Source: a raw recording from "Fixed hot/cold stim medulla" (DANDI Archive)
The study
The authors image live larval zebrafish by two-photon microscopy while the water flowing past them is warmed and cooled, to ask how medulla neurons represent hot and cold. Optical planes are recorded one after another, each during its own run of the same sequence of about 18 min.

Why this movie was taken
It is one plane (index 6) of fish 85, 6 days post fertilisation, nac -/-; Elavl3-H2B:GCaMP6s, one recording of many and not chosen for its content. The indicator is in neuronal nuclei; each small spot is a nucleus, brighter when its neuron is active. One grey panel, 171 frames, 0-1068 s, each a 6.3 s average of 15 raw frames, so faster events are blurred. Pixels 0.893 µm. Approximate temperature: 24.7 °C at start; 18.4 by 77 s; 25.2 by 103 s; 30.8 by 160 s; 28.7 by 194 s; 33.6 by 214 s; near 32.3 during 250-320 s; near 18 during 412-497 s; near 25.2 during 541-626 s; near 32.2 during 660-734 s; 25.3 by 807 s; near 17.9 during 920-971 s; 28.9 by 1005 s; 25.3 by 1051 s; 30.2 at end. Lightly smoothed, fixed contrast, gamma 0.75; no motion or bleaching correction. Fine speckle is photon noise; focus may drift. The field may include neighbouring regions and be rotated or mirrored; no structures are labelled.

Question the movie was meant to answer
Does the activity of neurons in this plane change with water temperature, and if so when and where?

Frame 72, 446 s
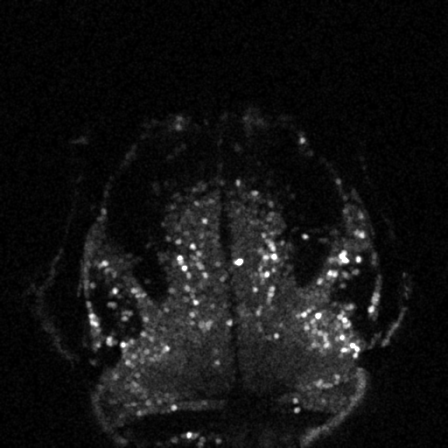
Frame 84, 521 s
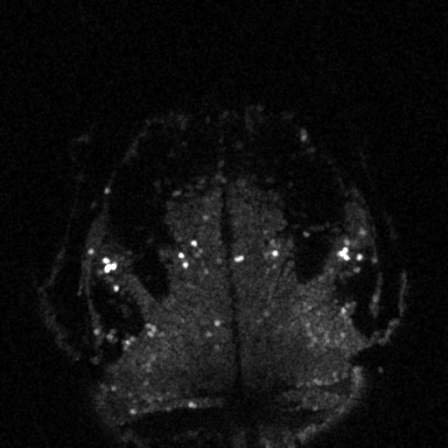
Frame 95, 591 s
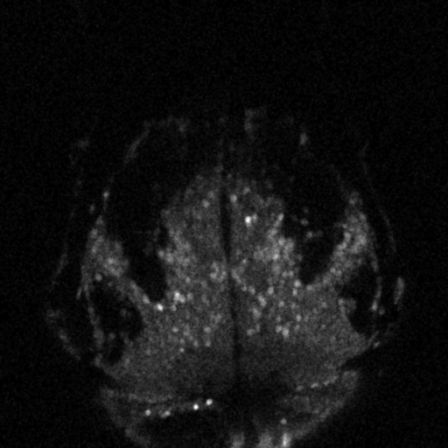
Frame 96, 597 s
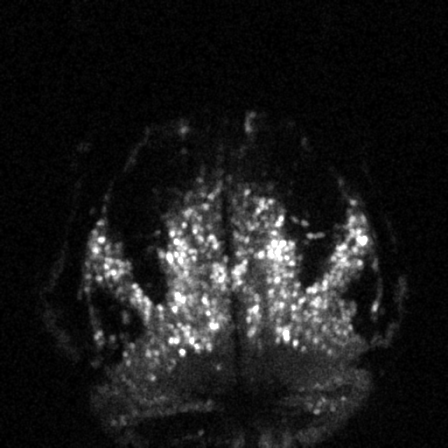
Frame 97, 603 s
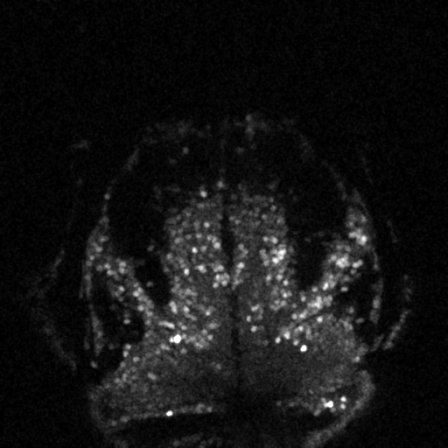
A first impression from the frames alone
The same nuclei build up late in cold holds and then fire strongly on rewarming and heating. In the frames, the group in the denser-cold-cluster half occupies the same place relative to the tissue at 446-484 s and 942-974 s (water held near 18 °C) and at 119, 515-547, 993 and 1005 s (rewarming or heating). It is already bright before rewarming is listed, strengthens as its cold-active neighbours go silent, and is almost off in steady 25 °C. A pure warming cell should be silent in a cold hold. Inference: these could be two-sided cells that slowly integrate prolonged cold and also respond to rising temperature, cells released from inhibition as cold input adapts, or two tightly packed cell types. The mirror group is active with it, though more weakly in the hold.

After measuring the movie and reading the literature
Hindbrain cells active in steady cold and warming
In one plane of one larval zebrafish, six nuclei in two mirrored hindbrain groups stayed dark while water cooled from hot to cold, lit up once it was steadily cold, stayed lit through rewarming and also answered heating, but the picture moved with temperature and no other movie showed these groups.

As the water cools, many nuclei in this plane light up, but two compact mirrored groups in the outer lateral bands do not. They come on once the water is steadily near 18 °C, stay on as it is rewarmed to 25 °C while cold-active neighbours go dark, then switch off; they also answer heating. This holds for 6 of 6 core nuclei, in 2 of 2 long holds. Cooling levels are .03-.08; late first hold .40-.88; rewarming .63-.90; steady 24-25 °C at most .17, or .19 in one wider window. The first reader was right about the pattern, less so about its shape: only the three L nuclei clearly strengthen on rewarming, R3 weakens, R1 and R2 are clipped, and the R nuclei rise soon after cooling ends.

Are they the same nuclei each time? Very probably. The cluster looks identical in hold, rewarming and heating, and map centres differ by at most .57 px. Late-hold activity, dark in cooling, occurs at 8 of 14 warming nuclei, against 6.4% of displaced positions; one of those eight lies outside the groups. Overlap in depth is not excluded: first-episode offsets exceed heating scatter in 5 of 6.

Movement is the serious threat. The image shifts over about ten pixels with temperature, and this correlates with all six traces (.53-.78); for L0 it fits better than any temperature model. In the first hold the plane changes as L0 and L1 come on, so that ramp is unsafe. But in the second hold the plane during cooling resembles the hold at least as well as rewarming planes do, with cells off in one and on in the others, and the R nuclei jump while tissue texture barely changes. Neighbours do opposite things at the same moment. I conclude the activity is real and its time course partly shaped by focus.

What causes it is untested. Cold level plus warming rate fits better than warming alone; slow cold integration adds little, and cold input gated off during cooling does about as well. R onset 5-16 s after cooling ends in 3 of 3 episodes suggests release from cooling (inference). 'Two-sided' is supported; 'slow integration' is not required.

The groups appear in 0 of 5 other movies, and fish 90 has lateral-band nuclei active on rewarming only. Planes are unmatched, so this is one plane of one fish. The nearest opened paper is the fly study PMC10624821, whose cells also fire at cooling onset. I found no report of this profile in zebrafish hindbrain and no paper for the dataset, whose own analysis may contain it.

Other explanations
1. Release or rebound once cooling stops. About 15%. For: R onset follows the end of cooling by 5-16 s in 3 of 3 cold episodes, whether the water then stays cold or warms. Against: L delays vary (17 s, then 22-47 s, then 22-35 s); rebound plus warming fits worse than cold level plus warming in 6 of 6, strongly for R3 (.46 v .72) but slightly for L (.52-.59 v .57-.64); cells are low after cooling slows at 807 s, though slow cooling continued then, so that is weak.
2. Focus or tissue movement. About 15% as main cause; probably shapes the L ramp in hold 1. For: y-shift correlation .53-.78 and R2 up to .76, plane change in hold 1. Against: on/off differs at equal plane similarity in the second hold; onset with little texture change in R; neighbours do opposite things at the same time. A small depth change too subtle for texture is not excluded.
3. Two cell types overlapping in depth. About 10%. For: pure types lie nearby; first-episode centre offsets exceed heating scatter in 5 of 6; one plane only. Against: six chance partners needed; 8 of 14 v 6.4% at displaced positions; second-episode centres agree better (.04-.49 px).
4. Behavioural state. About 5%. A whole-field event near 597 s shows such states; no behaviour record. Repetition in both holds argues against.
5. Direct temperature effect on the indicator. Under 1%: quiet pixels rise up to about 40% in cold and fall back on rewarming, unlike these cells; adjacent nuclei respond oppositely.
6. Display and averaging. Cannot make the effect: there is no projection, the whole run was used, and effects last tens of seconds against 6.3 s averages. They do clip R1/R2 and blur motion of up to nearly 2 px between frames, so fast structure and peak ranking are unreliable.

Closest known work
Nearest: PMC10624821 (passages opened), Drosophila broadly tuned thermosensory projection neurons and lateral horn targets (TLHONs). Same: neurons driven by both heating and cold; TLHONs respond to heating and have higher steady firing in the cold. Differs: fly; they also fire at cooling onset, whereas these cells are dark during cooling. Left as new: the zebrafish hindbrain case, and silence in cooling with activity in steady cold and in warming.
PMC9946826 (passages opened): mouse posterior insular cortex, cool-only, warm-only and broadly tuned neurons, transient or sustained and delayed. Differs: cortex, brief steps.
PMC8687733 (passages opened): rat spinal wide-dynamic-range neurons driven by noxious hot and cold. Differs: noxious range, no hold-then-rewarm.
PMC12151342 (passages opened): larval zebrafish neurons mixing temperature and movement; passages read show no cold-hold cells.
PMC11332243 (passages opened): human paradoxical heat on cooling; analogy only.
PMC5985529 (not openable): cited in PMC12151342 as the zebrafish heat circuit model; not a test here.

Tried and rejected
Slow cold integration as a necessary term: adds at most .11 in R2. Pure warming, or warming plus hot: R2 .11-.26 on R; on L .42-.53. Y-shift as sole gate: similar shifts occur with cells off (172-192 s, y 1.08; 0-28 s, y .10) and on (second long hold, y -.06; first, y 1.50); not dismissed as a contributor, since it fits L0 better than temperature does. Strict criterion in five other movies found no matching group, relative thresholds in three did not change this. The same search finds 8 dual nuclei in the main movie, so it works there; contrast and noise limit it elsewhere. A first script failed and was rerun. Not run: cross-validated fits with movement and texture as covariates. My earlier draft called hold-to-rewarming centre offsets comparable to heating scatter; that is not so in the first episode and is corrected.

